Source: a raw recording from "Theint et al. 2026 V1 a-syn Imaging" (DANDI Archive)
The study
Lewy body dementias involve alpha-synuclein aggregates in cortical neurons and impaired visual perception. Thy1-jRGECO1a mice were injected in primary visual cortex (V1) with alpha-synuclein pre-formed fibrils, which seed such aggregates, or a control solution, then imaged awake through a cranial window over the following months.

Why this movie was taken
It is one of many raw recordings collected to measure spontaneous and visually evoked activity, and was not chosen for what it shows. The mouse is awake and head-fixed before a black screen, 2 months after injection; the file does not say which injection it got. Two-photon imaging of upper-layer V1; jRGECO1a brightens when neurons and their processes fire and does not report aggregates. Left: fluorescence, fixed contrast. Right: same field, dF/F above each pixel's 30th percentile in this clip, 0% black to +80% white, smoothed, dim pixels damped; faint flickering grain is photon noise. Pixels 1.1 µm. Excerpt of 600 of 3000 raw frames (10 Hz), 4 averaged per frame: 150 frames, 0.4 s apart, 0 to 59.6 s. Frames are rigidly aligned; motion in depth remains, bleaching is uncorrected, and brief events are blurred. The picture may be rotated or mirrored.

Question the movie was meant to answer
Which cells or processes change in brightness without a visual stimulus, when, how often, and singly or together?

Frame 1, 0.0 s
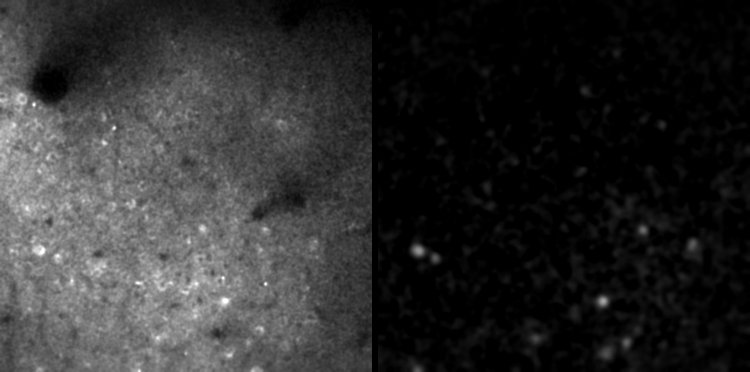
Upper-layer V1 in this awake mouse is in a sparse state: a handful of its neurons carry raised calcium while most of the population and the surrounding neuropil sit near baseline. The Thy1 promoter puts jRGECO1a mainly in excitatory pyramidal neurons. When such a cell spikes, calcium enters through voltage-gated channels, binds the sensor and brightens it, then is pumped out. In V1 of other Thy1-jRGECO1a mice, under anaesthesia, the signal halves within about 0.1–0.2 s (PMC6181368), and after viral delivery within about 0.4 s (PMC4846379), so a brief burst can be largely gone by the next 0.4 s sample.

In the fluorescence image, small bright somata lie in a felt of labelled dendrites and axons. Some tiny steady puncta are probably jRGECO1a stored in lysosomes, which responds less to calcium (PMC4846379). The dark round and elongated gaps are probably blood vessels, which lack sensor, and the dim tissue beside them is probably shadowed by vessels above.

In dF/F, two neighbouring soma-sized spots are raised together, a third is similarly bright some 210 µm away, and several are weaker. One frame cannot say whether the pair is driven by shared input or coincides by chance, nor whether these cells have just fired or stay elevated.

With no visual stimulus, such activity would come from recurrent cortical input, thalamus and arousal. The recording asks how often cells fire and whether they do so together. Seeded alpha-synuclein could alter this, but the injection is unknown and aggregates are invisible here.

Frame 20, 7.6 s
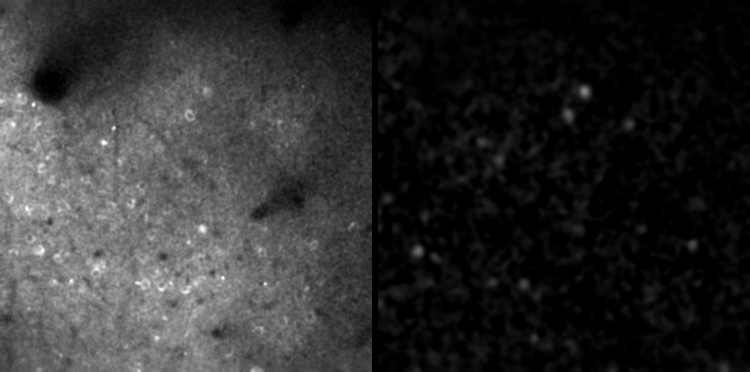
Activity passes between small, changing sets of neurons rather than staying in one group. The neighbouring pair and the distant bright cell had fallen most of the way to baseline by 0.4 s, so they were near the end of brief transients at the start, not persistently elevated. Different somata brighten at 5.2 and 6.4 s. Now two cells about 30 µm apart are raised, and at least one appears as a ring because the sensor fills its cytoplasm but spares the nucleus.

Some neurons recur. The brighter member of the first pair fires again at 2.0 s and more strongly at 3.2–3.6 s, each time with its neighbour at baseline, and is active now with the neighbour only faintly raised. The opening coincidence therefore does not mean fixed coupling. A cell far across the field is raised at several sampled moments with low ones between, suggesting repeated bursts.

Between sparse events, the field-wide signal is slightly raised near 2.4 and 6.4 s and sinks about 7% at 4.0 s. This is probably neuropil calcium following a shared arousal or network fluctuation. The steady puncta and fine tissue structure hardly change across it, so tissue movement is an unlikely cause.

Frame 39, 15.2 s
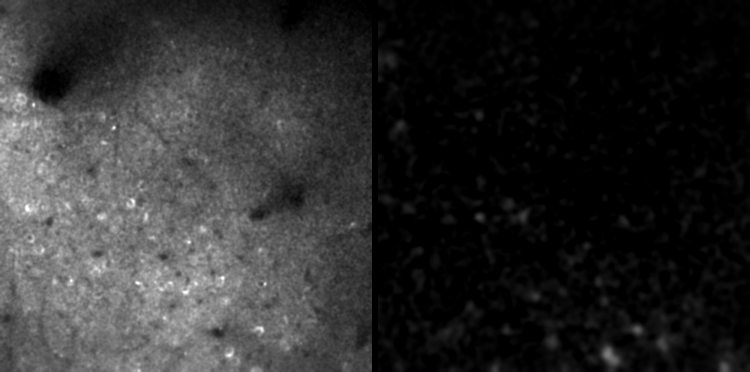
The upper-layer network stays sparse, and single neurons firing repeatedly dominate it. One soma near the elongated vessel gap rises at 8.8 s, peaks through 9.2–9.6 s, falls to near baseline by 10.4 s, then peaks again at 11.2 s and is mostly gone by 12.0 s. That fits two bursts of similar peak size. The first probably contained spiking for longer, since the sensor would otherwise have decayed between samples.

At 14.0 s three widely spaced cells are raised together. One belonged to the 7.6 s pair and now brightens without its partner, so their earlier coincidence need not mean fixed coupling. Another was raised at 11.2 s, low at 12.8 s, and active again.

By 15.2 s those transients have faded, and several somata along one edge are weakly raised. Two of them, about 45 µm apart, were also active together at 0.4 s, and one had fired without the other at 12.8 s. The steady puncta and fine tissue structure are unchanged, so these are probably weak bursts in real edge cells rather than a shift in depth. Two coincidences are too few to call them a local ensemble.

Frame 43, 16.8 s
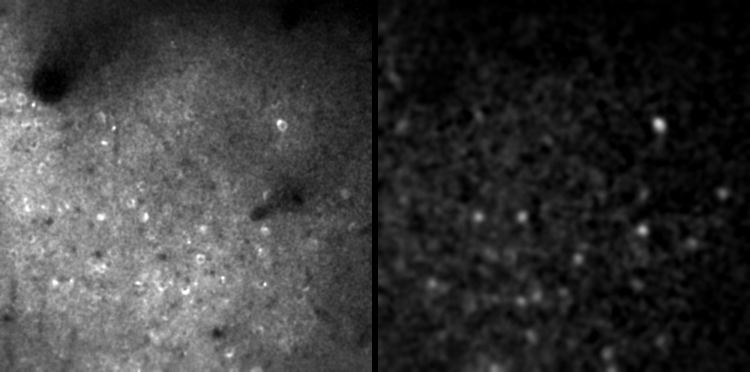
The network moves from one neuron firing alone to broader, loosely coincident activity. The somata along the edge lose their signal between 15.2 and 16.4 s, as expected from calcium clearance after weak bursts.

At 16.4 s one small soma brightens sharply with almost no company, having been near baseline at 16.0 s. By 16.8 s it has already lost a good part of that signal, which fits a short burst followed by calcium extrusion and sensor unbinding.

As it decays, a neuron about 50 µm away and several scattered others rise within one 0.4 s step. The strongest, a far cell with a clear cytoplasmic ring, was only faintly raised at 16.0 s. The neuropil around many of them brightens slightly too. Shared cortical or arousal-linked input could recruit such a dispersed set. The steady puncta keep their contrast through this step, so tissue movement is unlikely to explain the diffuse rise. The ordering does not show that the first cell drove the others.

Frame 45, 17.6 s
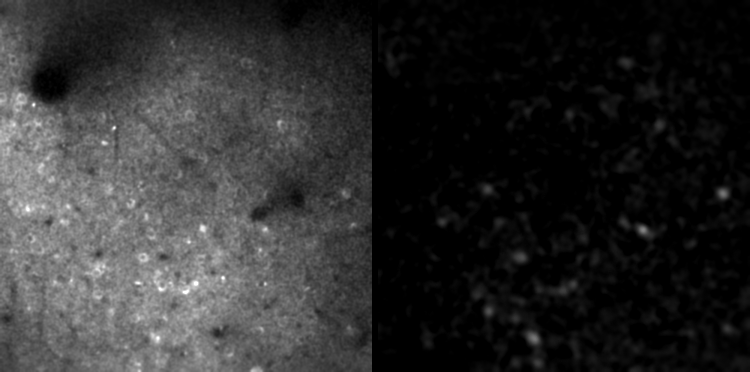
The loosely coincident activity peaks with changing membership, then collapses, so this is a brief network episode rather than one fixed set firing in unison. By 17.2 s both cells of the roughly 50 µm pair have lost most of their signal and the strong ring-shaped cell is fading, while a cell at the far side, only moderate at 16.8 s, becomes the brightest. Several lower somata rise with it, and a cell near the elongated vessel gap stays raised throughout. Staggered bursts riding on shared recurrent or arousal-linked input could produce this.

By 17.6 s most somata have dimmed and the neuropil has dropped across the field by about 8%. jRGECO1a in such mice can lose half its signal in under 0.2 s, so the ring cell's slower fade over 0.8 s suggests a few further spikes, and the far-side and lower cells keep some signal. The steady puncta and tissue structure do not change with the field-wide drop. It therefore most likely marks the end of shared input to dendrites and axons, rather than tissue moving in depth.

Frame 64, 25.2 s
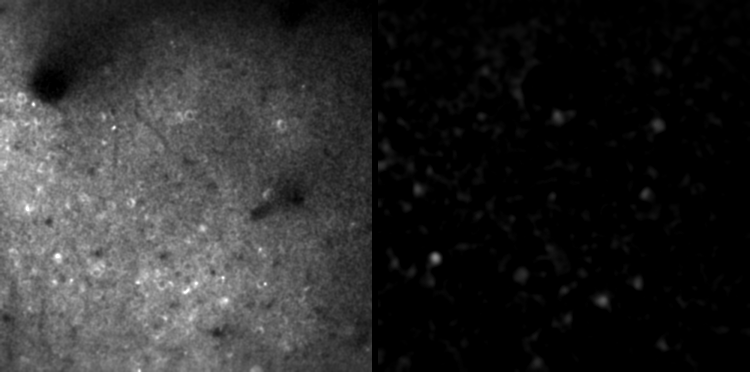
The neuropil and the cell bodies now vary partly independently, which suggests broad input changes on which individual neurons burst at different times. Diffuse calcium signal is back across the field at 18.8 s with few bright somata. By 20.0 s two neurons, one near the field edge, dominate. At 21.6 s both have faded, and many dispersed cells are moderately raised instead. At 22.0 s an upper soma jumps to the display ceiling, with a second strong cell near the elongated vessel gap. The upper soma is mostly back down by 22.4 s, as after a short strong burst.

The diffuse signal is low at 22.8 s, higher at 24.0 s, then sinks about 9% below its usual level at 24.4 s and is still low at 25.2 s. Its drop at 17.6 s was thus part of a repeated fluctuation, perhaps arousal-linked. The steady puncta keep their contrast at the low points.

One ring-shaped cell is raised at 21.2–21.6 s and weakly at 17.6 and 25.2 s, probably from repeated bursts. The bright neuron at 25.2 s lies about 20 µm from the strong edge cell of 20.0 s; these are the two members of the opening pair, now active at different times. Somata near the large vessel gap are raised together at 24.0 s and mostly low by 25.2 s.

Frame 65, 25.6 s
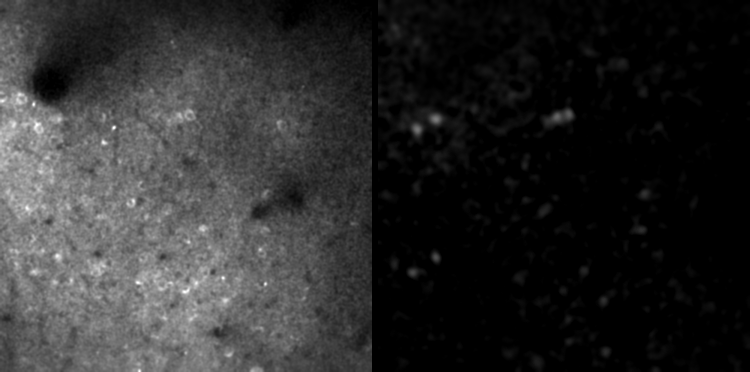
Activity moves to a different small set of neurons within one 0.4 s step, though the tissue probably shifts in depth at the same time. Two somata below the large vessel gap, roughly 25 µm apart, go from near baseline to among the brightest cells. In mid-field, the single raised soma of 25.2 s becomes a short row of at least two adjoining cells. Local shared input could recruit such neighbours together.

Meanwhile the bright neuron near the field edge loses much of its signal as a neighbour about 30 µm away rises. The recurring ring-shaped cell and several others drop almost to baseline, which fits calcium clearance after short bursts.

The fine dark vessel line has vanished, the elongated gap has changed outline, and several ring-shaped somata now look crisper, so some cells may have moved into or out of focus rather than changed firing. The slight neuropil rise around the vessel-side pair is equally ambiguous, so I would not yet call them an ensemble.

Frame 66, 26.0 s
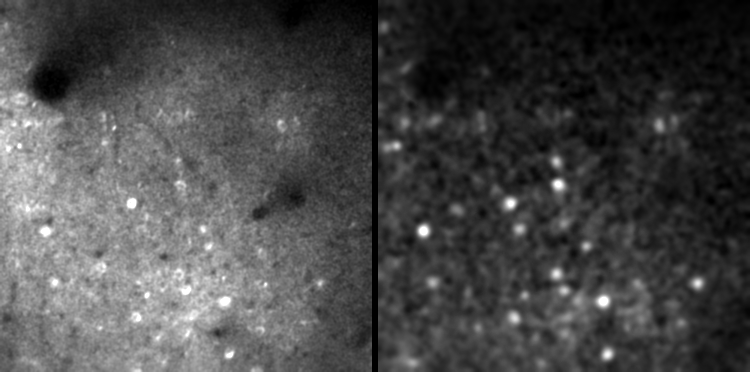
The network recruits its broadest set of neurons so far: about twenty somata, spread over more than 300 µm, brighten within one 0.4 s step while the neuropil rises by about 16%, most clearly among the lower cells. Calcium entry during near-simultaneous bursts best explains the strongest cells. One soma, only a modest ring at 25.6 s, is now brightly filled in the same place. Others, including a lower mid-field cell and one far to the side, rise from near baseline. Such a dispersed group points to shared recurrent, thalamic or arousal-linked input, but 0.4 s sampling cannot order the cells.

The vessel-side pair and adjoining row have faded as their crisp rings disappeared and the elongated gap changed outline again, so their signal at 25.6 s probably owed much to depth movement. The tissue is displaced now: the steady puncta lose about a fifth of their contrast, and spots in the upper band are doubled. The onset of displacement within this step suggests that the animal moved. A shift cannot by itself brighten so many cells and the neuropil, so movement and firing may share an arousal-related cause. In complete darkness, however, V1 excitatory cells of other mice were largely unresponsive to locomotion (PMC5030095), so running alone need not explain it.

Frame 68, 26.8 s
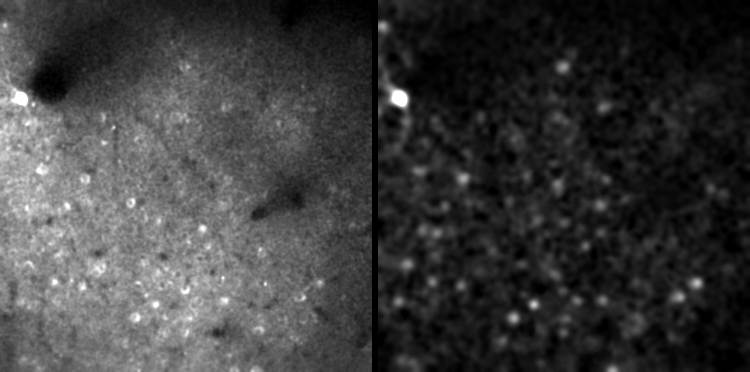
The broad recruitment continues with rapid turnover, and one neuron beside the large vessel gap becomes its strongest member by 26.8 s. At 26.4 s about twenty somata are still raised and the neuropil has fallen only partly. A lower soma, already strong at 26.0 s, peaks now with several neighbours, while some of the brightest earlier cells are dim or gone. Staggered bursts on a shared input would produce this. jRGECO1a can decay this fast between samples, although the tissue is still displaced, so some weaker gains and losses may be changes of focus.

By 26.8 s the lower soma has lost some of its signal, consistent with calcium clearance. The vessel-side neuron was a dim ring at 26.4 s, so it was already in view; its brightly filled soma best fits a strong, many-spike burst. Fine curved processes brighten above and below it, probably its dendrites taking in calcium as spikes back-propagate. About twenty other somata are raised more weakly, and the neuropil is still about 6% above its usual level, so the burst rides on a broadly active network rather than arising in a quiet one.

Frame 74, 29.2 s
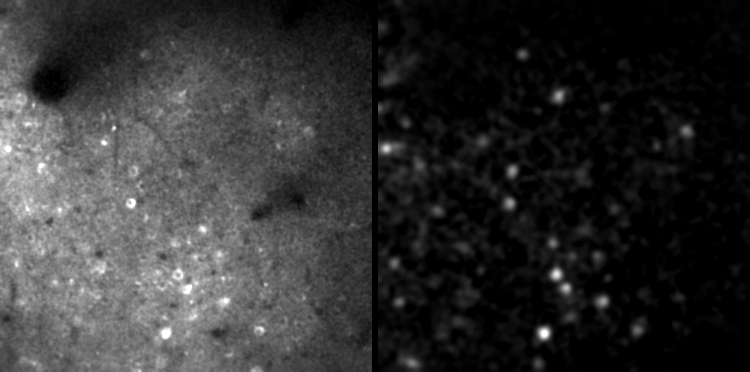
The vessel-side neuron ends its strong discharge, and activity moves to a different, partly sustained set of neurons. That soma stays at the display ceiling through 27.6 s, partly clears by 28.0 s and is near baseline by 28.4 s. A ring is still in view then, so calcium clearance after a prolonged or very large burst explains the fall better than loss of focus. One upper cell brightens at 27.6 s, fades, then brightens again at 28.8 s, which suggests two bursts.

At 28.4 s two mid-field neurons about 40 µm apart rise together, while a lower soma, weakly raised since 27.2 s, jumps. All three persist to 29.2 s, so repeated spiking probably maintains their calcium. More cells join at 28.8 s, including one on the vessel side of mid-field that almost vanishes by 29.2 s.

The neuropil falls by 29.2 s, leaving the sustained neurons behind. Waning shared input could do this, but the elongated vessel gap changes shape too, so tissue movement may contribute.

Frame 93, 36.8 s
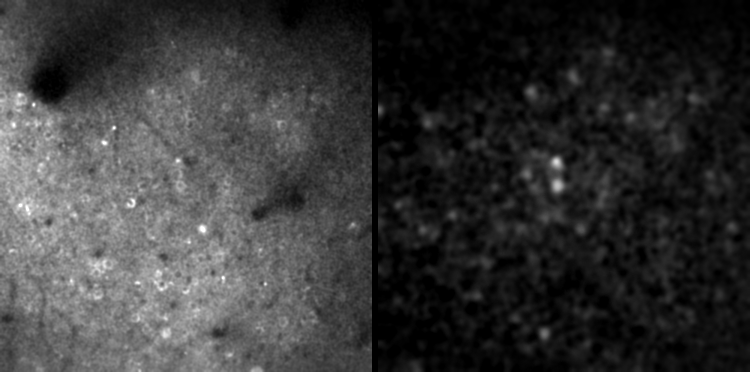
The network drops into its quietest stretch so far, then re-engages. At 30.0 s two lower neurons reach the display ceiling, and at 30.4 s the vessel-side neuron of 26.8 s bursts again at the same site. At 30.8 s most cells and the neuropil fall together, and by 31.2 s the diffuse signal is about 15% below its usual level. The steady puncta, whose contrast had been reduced, recover in the same step, as if the animal stopped moving and shared drive waned.

The lull is not continuous. At 33.2 s the neuropil returns almost to its usual level with about ten somata, including the vessel-side neuron, before sinking again at 34.0–34.4 s. An upper neuron stays raised to 33.2 s, and the vessel-side soma brightens again at 34.4 s, probably with more spikes.

The neuropil rebounds at 34.8–35.2 s with about ten dispersed somata. One lower neuron outlasts them, bright almost alone at 35.6 s and near baseline by 36.8 s. Two mid-field neurons about 25 µm apart are then active together, possibly through shared local input.

The diffuse loss is nearly even across the field, while the puncta keep full brightness above their surroundings. That argues against dimmer light and for falling neuropil calcium. Slow settling of the tissue in depth may still affect single cells.

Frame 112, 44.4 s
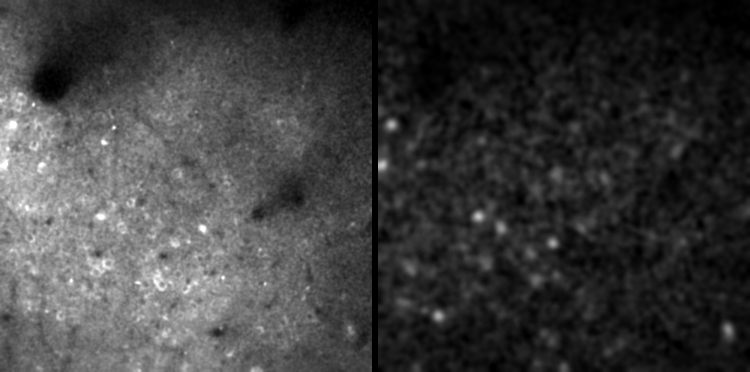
The network sinks into another lull, then re-engages through neurons that switch on at staggered times. The lower cell of the 36.8 s mid-field pair is still raised without its partner at 38.0 s. By 39.2 s its partner is the brighter one and several scattered somata have joined, so the pair shares active periods without firing in lockstep. At 40.4–40.8 s almost every soma is silent and the neuropil is about 12% below its usual level.

One neuron fires at 41.6 s, and by 42.0 s the neuropil is low again but a few others are active, including that lower pair cell. One of them is raised again at 43.2 s as a neighbour about 30 µm away brightens. It is low at 44.0 s but active once more at 44.4 s, beside the persisting neighbour. Local recurrent input could link them, but this order does not prove it. A lower ring-shaped cell is strongly bright at 43.2 s and gone by 44.4 s, which fits a burst and calcium clearance.

Neuropil is broadly raised again by 44.4 s, with two new somata at the edge below the large vessel. The steady puncta keep their contrast through the lull and the recovery, so this cycle is probably a real fall and rise of neuropil calcium rather than a change of depth.

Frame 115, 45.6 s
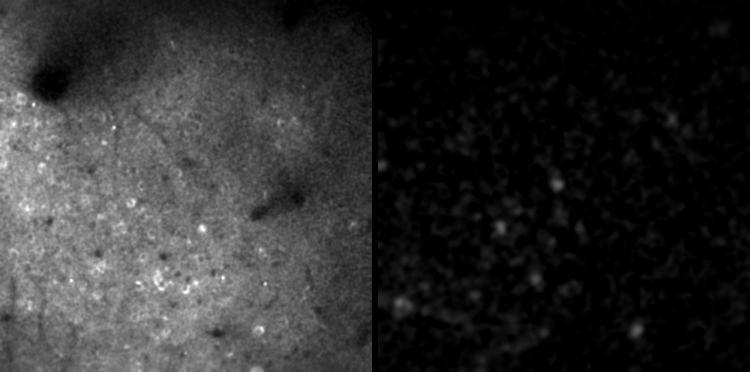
The raised state of 44.4 s ends in another abrupt, field-wide drop, after two dispersed sets of neurons have been active. By 44.8 s the edge cells below the large vessel and most other active somata have faded. One member of a mid-field pair about 30 µm apart stays bright, and a lower soma rises. At 45.2 s that lower soma peaks, both pair members are raised and the neuropil brightens with scattered cells. Renewed shared input could explain this, with the persistent pair member probably spiking repeatedly.

Within the next 0.4 s, neuropil falls by about 8%, back to slightly below its usual level, and the lower soma and brighter pair member lose most of their signal, though the partner keeps some. If spiking stopped early in the step, clearance and sensor unbinding can do this: in other Thy1-jRGECO1a mice the signal halves in under 0.2 s (PMC6181368). The steady puncta keep their contrast, so there is no sign that the tissue moved. Shared input probably waned, with the partner still firing weakly. One cell toward the lower far side is modestly raised, probably with a few spikes.

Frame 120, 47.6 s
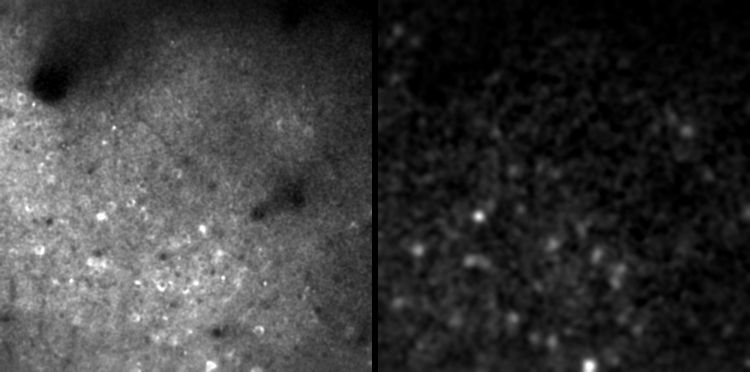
The network re-engages right after the drop, mainly through a few neurons firing on different schedules. Neuropil recovers within 0.4 s. With this sensor's fast decay, a sub-second pause in shared input could look like that, and the steady puncta show no tissue movement across it.

One mid-field soma, near baseline at 45.6 s, is bright at 46.0 s, about half as bright at 46.4 s, then climbs again to 47.2 s and is still strong at 47.6 s. Two or more bursts, with partial calcium clearance between them, probably explain this. Another neuron toward the middle peaks strongly at 46.4 s and is only weakly raised afterwards, as after one burst and perhaps a few later spikes. A soma at the lower edge is faintly raised at 46.0 s, strong from 46.4 s and highest at 47.2–47.6 s, probably through sustained spiking.

The lower far-side cell is low at 46.0 s, then brightens strongly as a ring at 46.4 s and fades, so it does fire. Two lower somata about 30 µm apart peak together at 47.2 s, perhaps sharing input. About ten somata are active at each sample, against a handful at 45.6 s. Single weak spots remain uncertain because a small local change of focus could still affect them.

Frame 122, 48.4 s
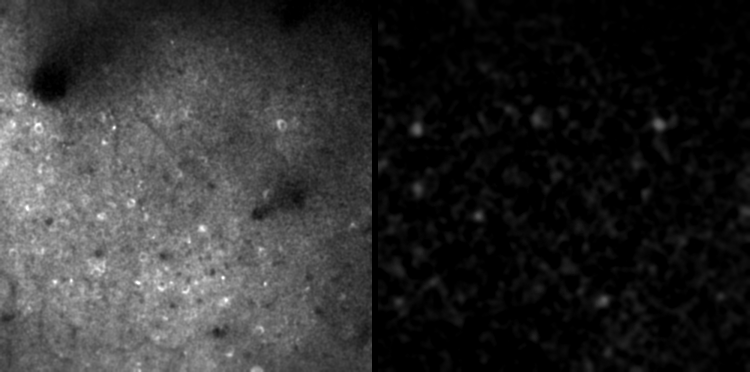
The network leaves its active state as neuropil calcium drops, and neurons lose signal at different rates. The neuropil is already low at 48.0 s and stays low at 48.4 s. The repeatedly bursting mid-field soma fades in two steps but keeps a weak signal in the same place, which suggests spiking that tapers off rather than stopping at once. Another soma about 75 µm away outlasts the first drop, still bright at 48.0 s, then almost vanishes by 48.4 s. The sustained lower-edge neuron halves within 0.4 s and is close to baseline at the next sample, a course that calcium clearance and this sensor's fast unbinding can explain once spiking ends.

By 48.4 s a cell below the large vessel, one on the far upper side and a lower one, the soma active at the very start, are modestly raised. The steady puncta keep their contrast and the fine tissue structure is unchanged, so weak firing in these cells is likelier than a depth shift bringing them into focus. Waning shared input probably explains the collapse, with each neuron's last spikes setting when its signal goes.

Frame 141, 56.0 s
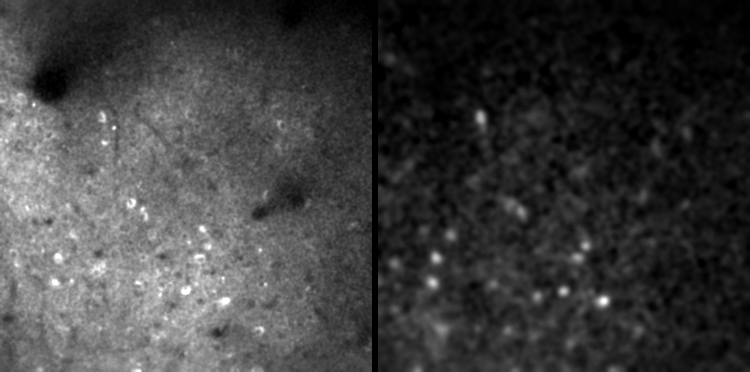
The network passes from solitary bursts through two broad recruitments with a deep lull between them. At 49.6 s one lower soma brightens strongly with little neuropil rise, and it is gone by 50.0–50.8 s, consistent with one burst. The far upper-side ring of 48.4 s is brightly filled from 50.4 to 51.2 s, so that cell fires, probably repeatedly.

At 52.0 s several upper neurons stay raised while the lower tissue is dark. At 52.4 s about twenty dispersed somata are raised with the neuropil, and at 52.8 s about twelve, several of them newly at or near the display ceiling. One step later, at 53.2 s, almost all are silent and the diffuse signal is about 14% below its usual level, where it stays through 53.6 s.

That loss is nearly even across the field, as in the earlier lulls, but the steady puncta keep their full brightness above it. Reduced light would dim them too, and movement would blur them, so a field-wide fall in neuropil calcium is likelier, perhaps a brief withdrawal of shared drive.

Signal partly returns by 54.8 s. By 56.0 s about a dozen somata, mostly lower and spread over more than 200 µm, are raised with the neuropil, which fits shared input. The brightest was also active from 48.4 to 50.8 s, so it recurs.

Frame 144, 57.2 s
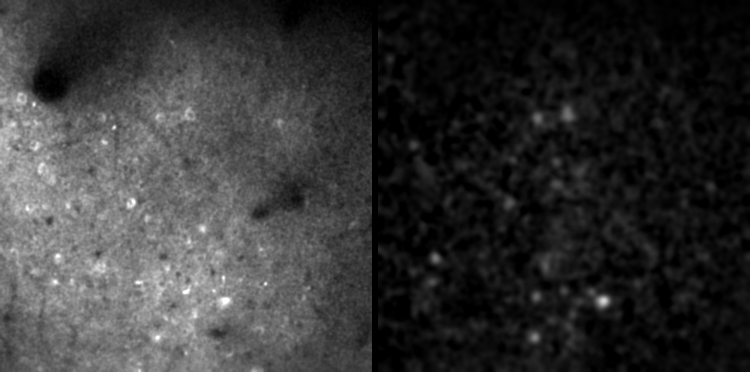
The broad recruitment peaks at 56.4 s, then breaks up, leaving one persistently active neuron. Two lower cells about 25 µm apart stay strongly raised together, and the recurrent lower neuron reaches the display ceiling, while the adjoining mid-field somata have already faded. Staggered bursts on shared input fit this.

By 56.8 s much of that set and of the neuropil rise has gone, and different weak spots appear. The upper member of the lower pair loses more than half its signal, then rises slightly in the same place at 57.2 s. A new burst would explain the rise, but the steady puncta have lost about a tenth of their contrast at 56.4–56.8 s and regain most of it by 57.2 s. Tissue movement, perhaps with the animal's own movement, may therefore have exaggerated the dip. The recurrent neuron stays bright throughout, though below its peak, consistent with continued spiking, since one burst would have decayed. The soma below the large vessel fades more gradually.

At 57.2 s neuropil is low and two upper cells about 35 µm apart are modestly raised. One occupies the site that burst at 22.0 s, so weak firing is plausible, although their rings have only just become visible as the fine curved vessel line faded.

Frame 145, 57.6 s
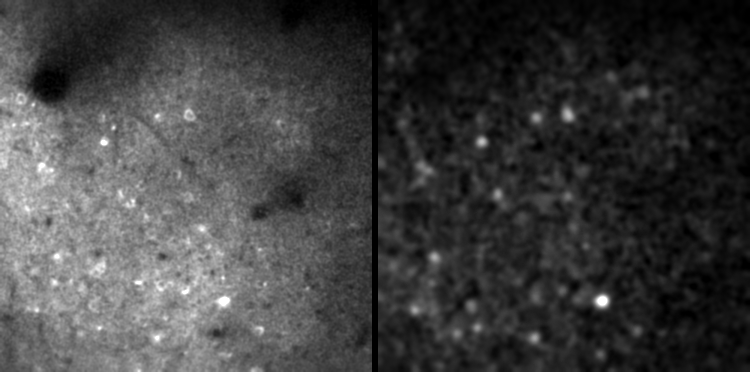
The recurrent lower neuron probably fires again, and activity spreads to a dispersed set of cells around it. That soma had dimmed by 57.2 s and now returns to the display ceiling. Clearance alone cannot raise its calcium, so new spikes are the likeliest cause.

A soma below the large vessel gap goes from faint to brightly filled in the same place, which fits its own burst. The two upper cells brighten even though the fine curved vessel line has reappeared. Loss of that line therefore need not explain their signal at 57.2 s, and real firing is now more likely.

About a dozen somata are raised, and the neuropil rises again by about 5%. In the lower pair the upper member holds its signal while its partner stays weak, so the two no longer follow each other. Shared input could drive the wider rise. However, a crisp mid-field ring has vanished and nearby spots have replaced it, and the steady puncta again lose contrast, so tissue movement in depth probably contributes to the fainter cells.

